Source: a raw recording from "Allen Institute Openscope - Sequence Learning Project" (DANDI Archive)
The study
Head-fixed mice on a running wheel passively watch three 2 s natural movie clips (A, B, C) while a multi-plane two-photon microscope images four visual cortical areas at two depths each. The project asks whether cortical neurons come to predict a learned sequence, and whether this is common to several areas.

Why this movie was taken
It is one of many recordings, an excerpt of a training session (one earlier on record), 32 min in, repeats 319-329 of 500 of A-B-C. Awake female mouse 703102, 136 days, Cux2-CreERT2;Camk2a-tTA;Ai93 (GCaMP6f in upper-layer excitatory neurons, brighter when a cell fires). Anteromedial visual cortex (AM), 187 µm deep. Left: fluorescence. Right: dF/F against each pixel's median in this clip, 0% black to +48% white; flickering speckle is noise. 142 frames, 0-59.32 s, about 0.42 s apart, each averaging 4 raw frames; 1.21 µm per pixel. Clips run back to back: A starts at 0.7 s and about every 6 s after, B 2 s and C 4 s later. Running is 0-2 cm/s until about 27 s, 4-12 at 27-36 s, 2 at 36-39 s, 12 at 39-42 s, then 20-24 until 57 s and 13 at the end. Authors motion-corrected it; smoothing and averaging hide fast events. Not chosen for content; may be uneventful.

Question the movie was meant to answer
Which cells in this field change fluorescence, when, and does this relate to the clips or to running?

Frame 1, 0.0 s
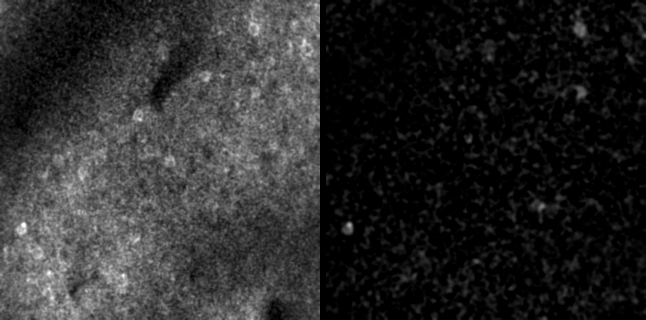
This is a sheet of layer 2/3 in anteromedial visual cortex, where excitatory neurons combine visual input with signals about the animal's own state, such as running. Spikes open voltage-gated calcium channels, and GCaMP6f in the cytoplasm brightens as it binds the calcium that enters, then dims over several hundred milliseconds as calcium is cleared. Several somata appear as small rings because the indicator is largely kept out of the nucleus. The haze between them is probably dendrites, axons and out-of-focus cells. Blood vessels carry no indicator, so the dark elongated gaps are probably vessels in the plane, and the broad dark band across one corner is probably the shadow of a larger surface vessel.

The recording asks whether these neurons follow the repeating A-B-C clips, the change from rest to running, or neither.

At this moment clip C is about 1.3 s old and the mouse is almost still. The population is mostly quiet: only a handful of cells stand above their own median. The clearest is a compact soma at the edge of the field, along with two toward the opposite corner, one lit as a crescent, as expected of cytoplasm around a nucleus. Sparse firing is typical of layer 2/3, and one frame cannot tie these cells to the clip.

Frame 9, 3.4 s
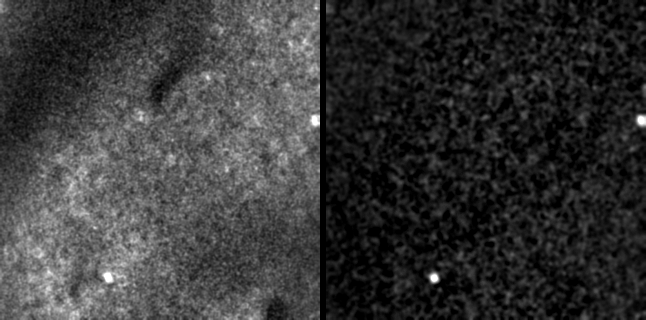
The active set of neurons turns over within a second, as expected of brief, sparse bursts. The cells seen at rest dim quickly: the compact soma at the field edge is faint by 0.4 s and dark by 1.3 s, fitting calcium clearance after spiking stops. One cell beside the large vessel shadow lights at 0.4 s, three others around 2.1 s late in clip A, then a new trio at 2.9 s.

Soon after clip B begins, one of that trio, near a small vessel, brightens strongly by 3.4 s, probably as more spikes add calcium. A second cell at the far border appears equally bright within one frame. The mouse is nearly still, so running probably does not explain them; clip B might, but spontaneous firing remains possible after one presentation. The faint rise elsewhere is just as large in the vessel shadow, where labelled tissue is scarce, so it is probably stray light from the screen rather than neuropil activity.

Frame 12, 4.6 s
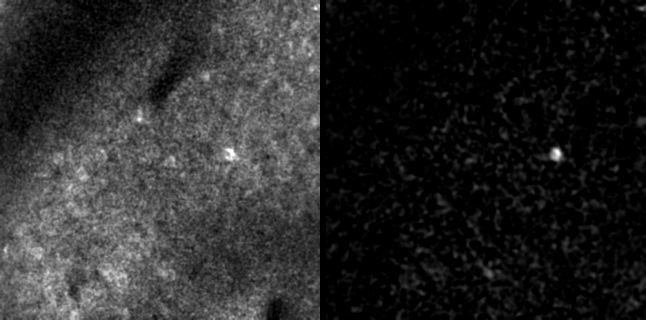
Activity passes from one small set of neurons to another while clip B plays and the mouse stays nearly still. The two cells that were bright at 3.4 s stop firing, or nearly so. The one beside the small vessel dims stepwise, to less than half by 4.2 s and to nothing by 4.6 s, as expected when calcium is pumped out after a burst. The border cell is already faint by 3.8 s, which suggests a briefer burst.

Another soma toward the nearby corner flashes only at 4.2 s. A mid-field soma then lights abruptly at 4.6 s, just before clip C, its signal uneven as if cytoplasm surrounds a dimmer nucleus. These staggered onsets could mean that different cells prefer different moments of clip B, but independent spontaneous bursts would look the same. The next B, from about 8.7 s, offers a test: stimulus-driven cells should tend to fire again at matching delays.

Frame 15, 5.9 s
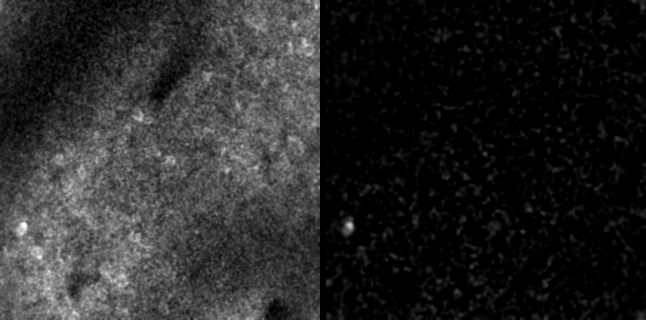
The population goes nearly silent as clip C begins, then a single neuron fires. The mid-field soma's burst was brief: only a faint trace remains at 5.0 s and none at 5.5 s, as expected when spiking stops and calcium is cleared. The weak rise across the whole field at 5.0 s is just as large in the vessel shadow, where there is little labelled tissue, so stray light from the clip on the screen is likelier than a neuropil response to clip onset.

At 5.9 s, about 1.2 s into clip C, one soma near the far border lights within a single frame, probably from a short burst. A neighbouring ring-shaped cell stays at baseline, so this is one cell's firing rather than a local wave.

It lies in the same place as the compact border soma of 0.0 s, which was active at almost the same point in clip C, about 1.3 s in. One neuron firing twice at a matching delay is the first hint of a repeatable response, but two firings could still coincide by chance. The next C, from about 10.7 s, will test it near 12 s.

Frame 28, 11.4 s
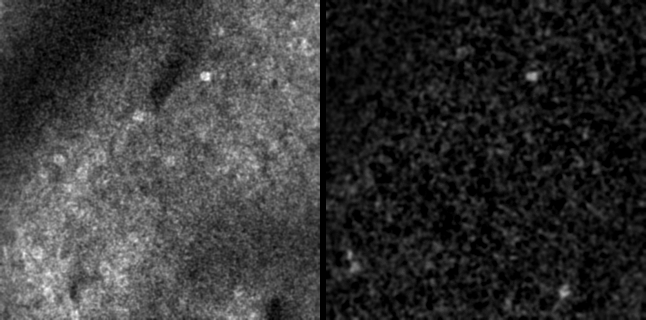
Small sets of neurons keep taking turns firing while the mouse stays nearly still, so running does not explain the turnover. The border cell of 5.9 s fires harder at 6.3 s, past the display limit, then dims by 6.7 s as calcium is cleared. At 7.6 s, about 0.9 s into A, a soma centred some 6 µm away lights, so an adjoining neuron is likelier than a second burst. A mid-field soma then fires strongly at 8.0 s, in the place of one lit at 2.1 s, at nearly the same delay in A.

As clip B begins, one soma of the 2.9 s trio fires again in the same place, much more strongly, from 8.8 to 9.3 s. Several scattered cells follow at 9.7 to 10.1 s. The mid-field soma of 4.6 s returns at 10.5 s, again about 1.8 s into B, and is silent by 11.4 s.

Three neurons thus repeat their delays from one cycle to the next, which favours clip-locked firing, though two trials remain few. At 11.4 s a cell beside the vessel gap lights early in C, together with a soma at the lower border and a weaker pair near the adjacent edge. The 12 s test is still ahead.

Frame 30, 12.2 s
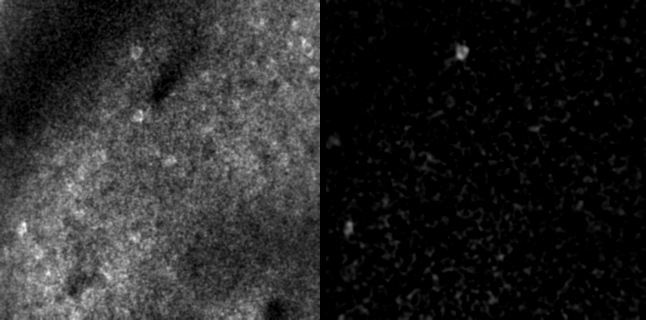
The edge neuron fires in a third successive clip C at the same delay, so the 12 s test favours clip-locked firing. Before it, the cell beside the vessel gap is back at baseline by 11.8 s, consistent with a very brief burst, while the soma at the lower border stays lit through 11.8 s, probably from further spikes. Both are quiet by 12.2 s.

About 1.5 s into C, the edge soma of 0.0 and 5.9 s then lights again in the same place, more weakly than before. Roughly one-cycle spacing on three occasions makes chance a weaker explanation.

A ring-shaped soma between the vessel gap and the large vessel shadow lights with it, more strongly. A cell in the same place fired at 0.4 s, also late in C, but gave no clear signal in the C between. If the clip drives it, it does not do so on every trial, as is common for sparsely firing cortical cells. The mouse is still near rest, so running is not needed for either response.

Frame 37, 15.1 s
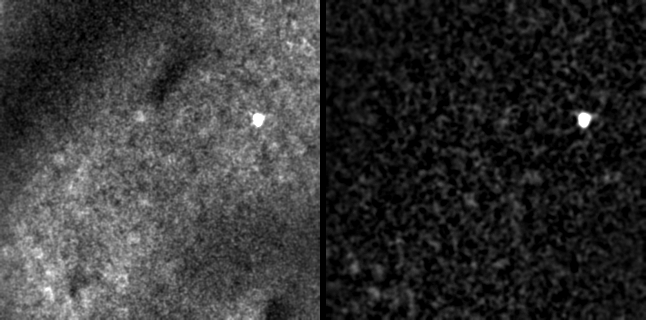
One neuron fires far more strongly than its neighbours as clip B starts, for the third cycle in a row. It is modestly lit at 14.7 s, around the change from A to B, and by 15.1 s exceeds the +48% display limit, probably from a dense burst of spikes. Its solid appearance may reflect that limit. It lies in the same place as the soma lit at 2.9 s and from 8.8 to 9.3 s, so a response tied to the start of B is likelier than spontaneous firing.

Before this, the ring-shaped soma stays lit through 12.6 s and is dark by 13.0 s, as expected of calcium clearance. A different cell fires just after A begins, at 13.0 s, and is quiet by 13.5 s. The mid-field soma that fired midway through A at 8.0 s stays almost silent this time, so its response is not reliable. A few scattered cells rise late in A, most clearly at 14.7 s, then mostly fade.

The mouse is still nearly at rest, so running is an unlikely cause. The diffuse rise at 15.1 s is as large in the vessel shadow and came at the same stage of B before, so it is probably stray light from the screen.

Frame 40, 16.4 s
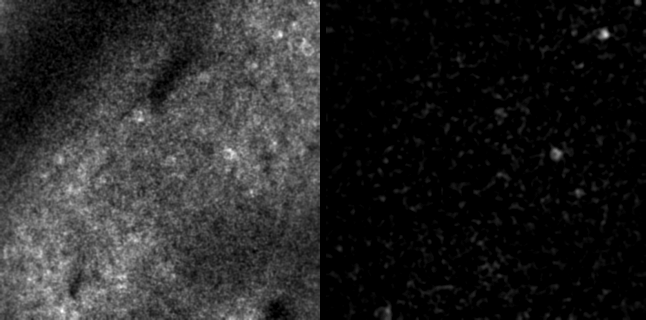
The strongly firing B-onset neuron falls silent while B continues, and other cells take over one at a time, much as they did in the previous cycle. It still exceeds the display limit at 15.6 s but is only a faint trace at 16.0 s. It fell just as steeply from 9.3 to 9.7 s, so the end of its burst and calcium clearance probably suffice to explain the drop.

A cell between the vessel gap and the large shadow is lit at 15.6 s and faint by 16.0 s; it was also lit at 9.7 s, at a similar delay in B. A compact soma toward the opposite corner then fires strongly at 16.0 s and is dimmer by 16.4 s, in the place where one fired late in B at 4.2 s and more weakly at 10.1 s. At 16.4 s a mid-field soma lights as a ring, with weaker rises in a few others.

This ring is the mid-field soma of 4.6 and 10.5 s, again about 1.7 s into B, so clip-locking gains support. Different moments of the clip probably drive these cells in turn. With the mouse still near rest, running remains an unlikely cause.

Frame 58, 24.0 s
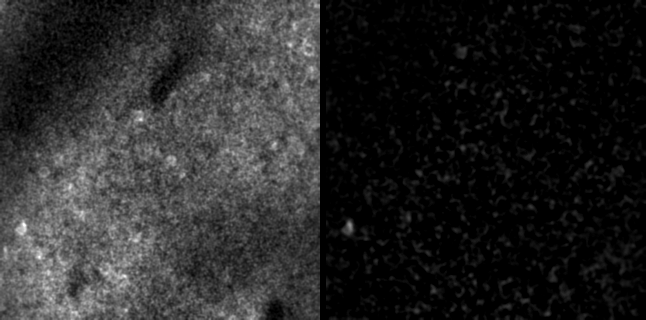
Several neurons now repeat their places in the cycle, the best evidence yet for clip-locked firing. The mid-field soma brightens further at 16.8 s, probably as spikes add calcium, is silent at 17.7 s, and fires again at 22.7 s as B gives way to C, its fourth B in a row. The B-onset soma is very bright from 20.6 to 21.5 s, also for the fourth time. The edge soma fires at 18.1 and 24.0 s, both about 1.2 s into C, so it has fired in every C so far.

Other responses are less regular. The soma lit early in A at 13.0 s returns at 18.9 s in the same place. A second mid-field soma, weakly lit late in A around 2.1 s, exceeds the display limit at 20.6 s, having been silent at this point in the two cycles between. Others take brief turns late in A at 20.2 s.

The mouse remains near rest, so locomotion is an unlikely driver. The diffuse rises at 18.9 and 21.5 s are as large in the vessel shadow, so they are probably stray light rather than population firing.

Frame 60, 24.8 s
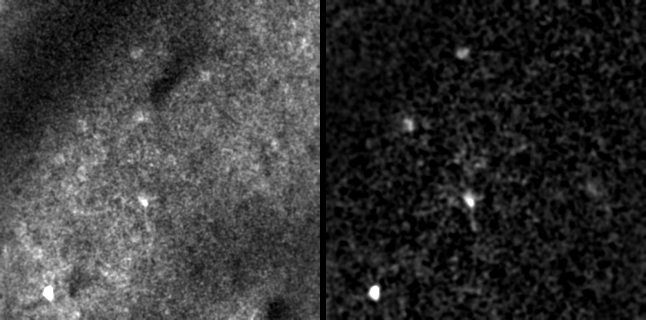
A new set of neurons takes over as C gives way to A. The edge soma stays lit through 24.4 s and is dark by 24.8 s, fitting the end of its spiking and calcium clearance. A soma between the vessel gap and the large shadow, barely lit at 24.0 s, peaks at 24.4 s, about 1.7 s into C, and then dims. It lies where a cell was active late in C at 0.4 and 12.2 s, so one neuron probably prefers late C, and has so far responded in alternate cycles.

At 24.8 s two somata become very bright. The mid-field one has a thin lit process, probably a dendrite filled with calcium during a strong burst. The other rose weakly in the same place near this clip change at 0.8 and 12.6 s. A third cell, near the shadow, rises less. A began only about 0.1 s before, so late C, the first images of A or spontaneous firing could each be responsible. The whole field also rises, as much in the vessel shadow as in tissue, which fits stray light from the screen and would not light isolated cells. Sustained running has not begun.

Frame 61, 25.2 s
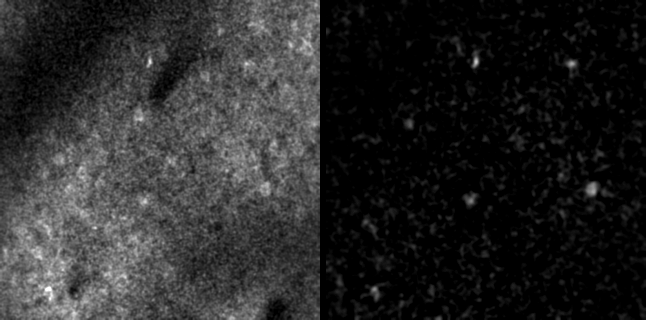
The neurons that fired at the C-to-A change fall back as a different few become active, about 0.5 s into A. The two very bright somata of 24.8 s keep only weak signals, and the mid-field cell's lit process is gone. Calcium clearance after spiking stops probably explains this, and thin dendrites generally clear calcium faster than somata. The whole-field rise reverses in the vessel shadow too, as expected of stray light that follows the clip's brightness.

A soma far across the field, already faintly lit at 24.8 s, brightens further, probably from added spikes. It lies where a cell fired early in A at 13.0 and 18.9 s, so a response to early A is likely. Two others light within this one frame: a narrow crescent beside the vessel gap, offset from the cell lit nearby at 24.8 s, and a compact soma toward the opposite corner. These could also be early responses to A, but spontaneous firing fits too. Sustained running has still not begun.

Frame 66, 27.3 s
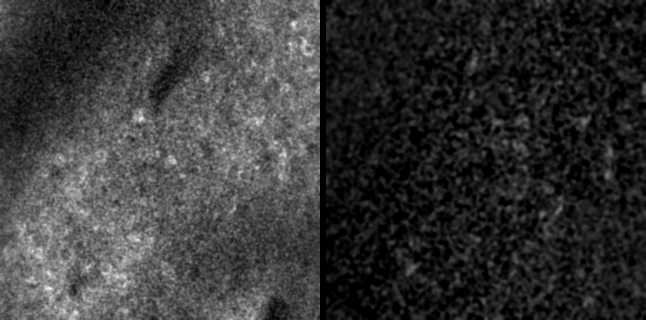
A group of neurons fires together midway through A, then B begins with the B-onset neuron. About 1 s into A, at 25.7 s, at least two adjoining somata light within one frame, with a small bright spot beside them, perhaps a dendrite or the edge of a cell. By 26.1 s one of the pair and a separate mid-field soma exceed the display limit. The mid-field soma is the one that fired midway through A at 2.1 and 8.0 s; its short lit processes are probably calcium-filled dendrites. The other soma of the pair nearly vanishes, then returns at 26.5 s while its neighbour stays lit, so two bursts are likely. The crescent beside the vessel gap lengthens into a thin streak before fading, so it may be a dendrite rather than a soma.

This cluster precedes sustained running. Rising arousal, which often precedes locomotion in other recordings, could have enlarged it, since the mid-field soma was weak in the last two A clips. At 26.9 s the B-onset soma fires in its fifth B in a row, and it is faint by 27.3 s as running starts. The diffuse rise then includes the vessel shadow, so it is probably stray light rather than running-driven firing.

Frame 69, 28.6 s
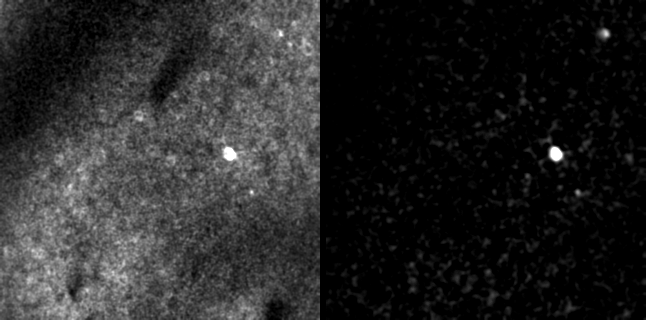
A few neurons fire during clip B as running begins, but the population as a whole is not recruited. About 1.1 s into B, at 27.8 s, three somata light: one beside a small vessel, one at the border and one near a corner. The first two are quiet, or nearly so, by 28.2 s, suggesting brief bursts. The corner cell stays bright through 28.2 s and then dims, probably because it kept spiking longer before calcium was cleared; it has fired late in every B so far.

At 28.6 s, about 1.9 s into B, a mid-field soma jumps past the display limit within one frame, probably from a dense burst. It is the neuron that fired near this phase at 4.6, 10.5, 16.4 and 22.7 s, so its timing follows late B both near rest and as running starts.

Running could add to this response, but one trial cannot show it. The background falls even in the vessel shadow, as it does late in B in other cycles, so the drop is probably less stray light from the screen rather than suppression of firing.

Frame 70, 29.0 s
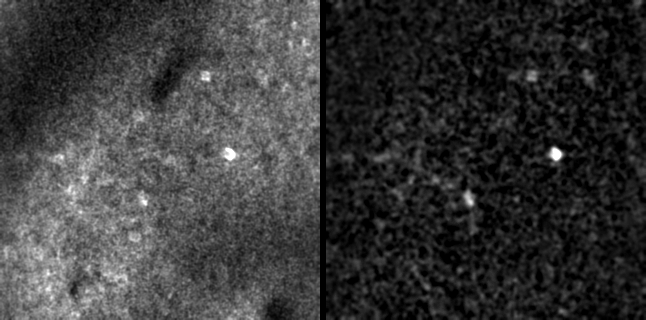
The mid-field neuron stays strongly lit as clip B gives way to C, while two other cells begin to brighten. Its soma is still near the display limit at 29.0 s but slightly smaller, so it may have stopped spiking and be clearing calcium. A few further spikes would also fit, because the display limit hides its true peak. The corner cell, which had been dimming since 28.2 s, is now close to baseline.

About 0.3 s into C, an elongated soma lights with a faint streak running from one end. It is the cell that was very bright at 24.8 s, and the streak follows the process seen then, so it is probably a dendrite. Because that earlier burst came as A began, the neuron is not tied to one clip. A soma beside the vessel gap rises more weakly, where a cell fired early in C at 11.4 s. Clip onset, running or spontaneous firing could explain either. The background rises again, in the vessel shadow too, which fits stray light from the screen. Even during running, firing remains sparse.

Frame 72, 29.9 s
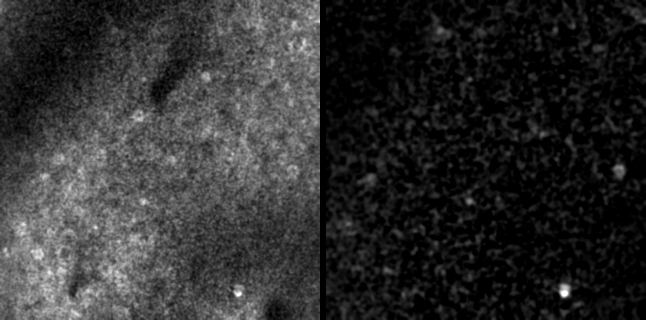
A new set of neurons fires early in clip C, then nearly all fall quiet within about 0.4 s. The mid-field soma is only a faint trace by 29.4 s, about as steep a drop as after its earlier bursts, so its spiking had probably stopped and calcium was being cleared.

The cell beside the vessel gap brightens sharply at 29.4 s, so its weak rise at 29.0 s was the start of real spiking. A soma toward the nearby corner flashes with it, and both are near baseline by 29.9 s, when the elongated soma is also only a trace. A lower-border soma lights at 29.4 s and stays strong, probably through continued spiking. At 29.9 s a weaker edge cell appears.

The gap cell and the lower-border cell are the two that fired together at 11.4 s, also about 0.7 s into C, the second again staying lit longer. The lower-border cell fired at this phase at 23.6 s too, so it probably prefers early to mid C, while the gap cell responds on fewer trials. Running could modulate them, yet firing remains sparse.

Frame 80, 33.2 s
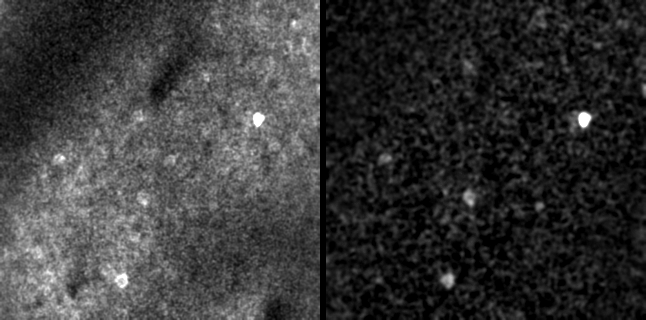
Late C gives way to a dense run of firing through clip A, then the B-onset neuron opens clip B. As the lower-border cell fades at 30.3 s, the edge soma exceeds the display limit at its usual point late in C, and is quiet by 31.1 s. Another soma, farther along the lower border, fires past the limit at 30.7 s, before A begins, and is still bright at 31.1 s when a distant soma joins it. That one dims through 31.6 s as several neighbours light. At 32.0 s a mid-field soma fires strongly, and its lit processes are probably dendrites filled with calcium.

This is the mid-field soma of 8.0 and 26.1 s, at a matching phase of A, which favours a clip response over arousal alone. At 32.8 s the B-onset soma lights and peaks beyond the limit by 33.2 s, in its sixth B in a row.

The soma of 30.7 s fires again early in B, so it does not prefer a single clip moment; it first appeared at 29.4 s, after running began, so running, arousal or spontaneous bursts could explain it. Running still does not recruit the whole population.

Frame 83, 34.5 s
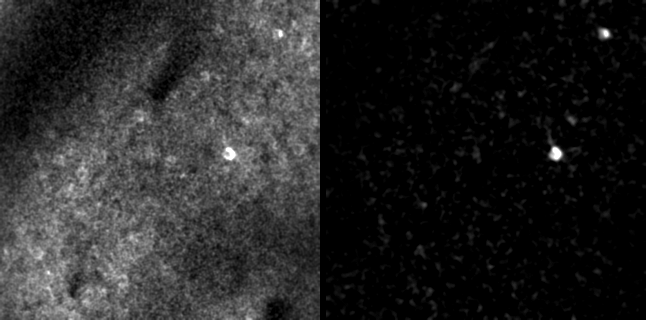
Through clip B, several neurons fire in an order that closely repeats an earlier cycle, which strengthens the case for clip-locked activity. The very bright B-onset soma of 33.2 s is dimming by 33.7 s as an adjoining cell lights; the pair is weak at 34.1 s and nearly gone by 34.5 s. A cell between the vessel gap and the large shadow peaks at 33.7 s, a corner soma brightens to 34.1 s, and the mid-field soma passes the display limit at 34.5 s. The thin lit process on the mid-field soma is probably a calcium-filled dendrite.

The same four cells fired in this order from 15.1 to 16.4 s, at nearly the same delays in B: onset, gap, corner, then mid-field. The mid-field soma has now lit near the end of B in six successive cycles, which chance explains poorly. The earlier sequence came near rest, so running seems unnecessary, though it may alter response size. The background fall at 34.5 s includes the vessel shadow and recurs at this stage of B, so it is less stray light rather than suppressed firing.

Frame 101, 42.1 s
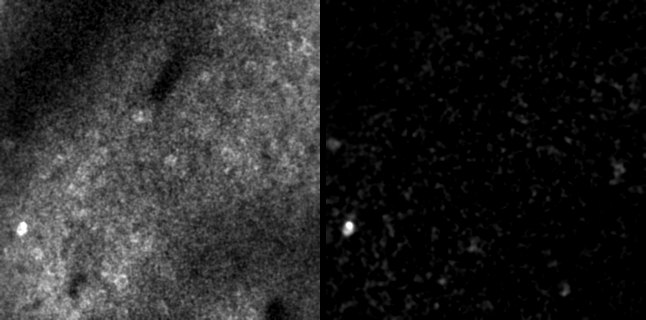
Most of the clip-locked neurons keep their places as the mouse nearly stops at 36 to 39 s and then runs again. The B-onset soma saturates at 39.1 s and the corner soma fires at 40.0 to 40.4 s. The mid-field soma lights at 40.4 s and exceeds the display limit across its whole width at 40.8 s, its seventh B in a row. By 42.1 s the corner and mid-field cells are dark, as expected once spiking stops and calcium is cleared.

The lower-border soma of 29.4 s fires at 35.8 s and again at 41.7 s, both about 1 s into C. The edge soma joins at 42.1 s, having almost missed the previous C.

The mid-A soma, saturated at 26.1 and 32.0 s, gives only a weak signal near 38 s while the mouse is slow. It was strong near rest at 8.0 s, so running is not required, but arousal could set its gain. The irregular lower-border soma of 30.7 s returns strongly at 41.2 s, once running resumes. The field-wide rise at 39.5 s includes the vessel shadow, so stray light is likelier than recruitment.

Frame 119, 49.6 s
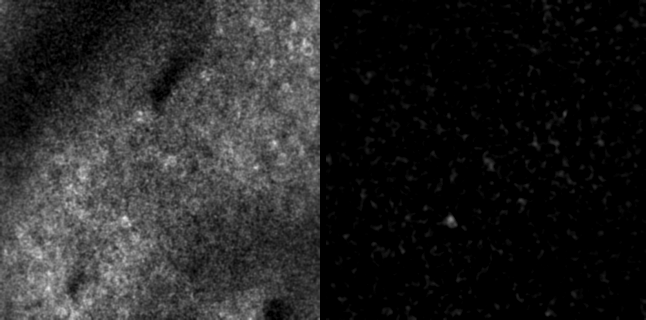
The cycle runs again at fast running speed, with each neuron at its usual point. The mid-A soma saturates at 43.8 s with thin processes radiating all round it, probably dendrites flooded with calcium by a strong burst. At 44.6 s, as A changes to B, three compact somata are lit: this cell, the late-A soma last very bright at 20.6 s, and the B-onset soma. Near the small vessel, a star-shaped signal, probably a soma with calcium-filled dendrites, lights as it did more weakly late in earlier A clips.

The B-onset soma is still bright at 45.9 s, probably through further spiking, while the rest are dark. The mid-field late-B soma saturates at 46.7 s and stays bright at 47.1 s, just into C, its eighth B in a row. This time the corner cell is silent, so even regular responders can fail. The edge soma returns late in C at 48.0 to 48.4 s, in the place where it lit at 24.0, 30.3 and 42.1 s. The mid-A soma begins to brighten again at 49.6 s.

Fast running still leaves firing sparse; it may scale responses, but does not recruit the whole population.

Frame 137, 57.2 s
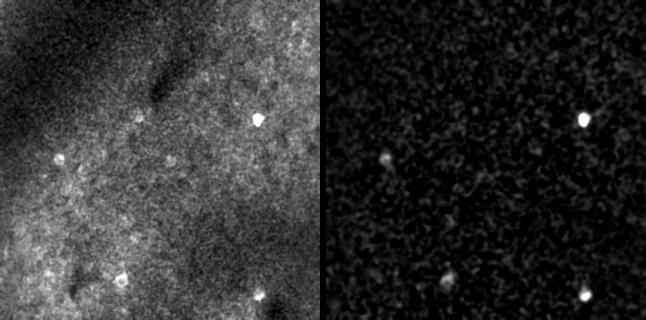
Two successive cycles of the same relay play out at fast running speed, another good case for clip-locked activity. The mid-A soma, only just brightening at 49.6 s, saturates at 50.1 s; the late-A soma follows at 50.5 s, and the B-onset soma exceeds the display limit at 50.9 s, with short lit processes that are probably calcium-filled dendrites. The mid-field late-B soma then saturates at 52.6 s with a long lit dendrite, its ninth B in a row. In C the lower-border soma fires at 53.4 s and the edge soma, more weakly, at 54.3 s.

The next cycle repeats the order: mid-A at 56.0 s, late-A at 56.4 s, B-onset saturated again in the same place at 57.2 s. The B-onset soma is the cell that fired near B onset at 15.1 and 33.2 s and in every other B so far.

Other cells take single turns; three join the B-onset neuron at 57.2 s, one of them the lower-border cell that first appeared once running began. The mouse runs fast until about then, yet firing remains sparse, so running alone does not explain this timing.

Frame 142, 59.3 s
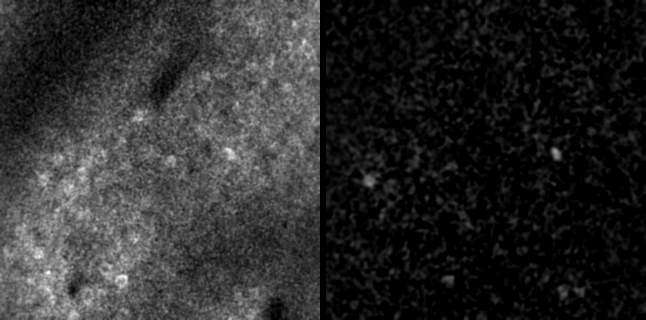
The B-onset neuron hands over to the mid-field neuron in the order seen 24 s earlier, strong evidence that these cells follow clip B. The B-onset soma dims by 57.6 s as an adjoining cell lights beside it; only that neighbour is faintly visible at 58.1 s. Its companions of 57.2 s also fade, probably through calcium clearance.

About 1.8 s into B, the mid-field soma lights at 58.5 s with fine processes that are probably dendrites. It stays beyond the display limit at 58.9 s, just into C, then falls sharply at 59.3 s as spiking presumably stops. It has now fired at the end of all ten B clips, and the B-onset soma at the start of all ten, so chance is very unlikely. A few cells rise weakly early in C.

The mouse has been near rest, slow and fast across these repeats, so running does not set this timing, though it may scale responses. The clip's images could drive it directly, so this repetition alone does not show that the cells predict the sequence.

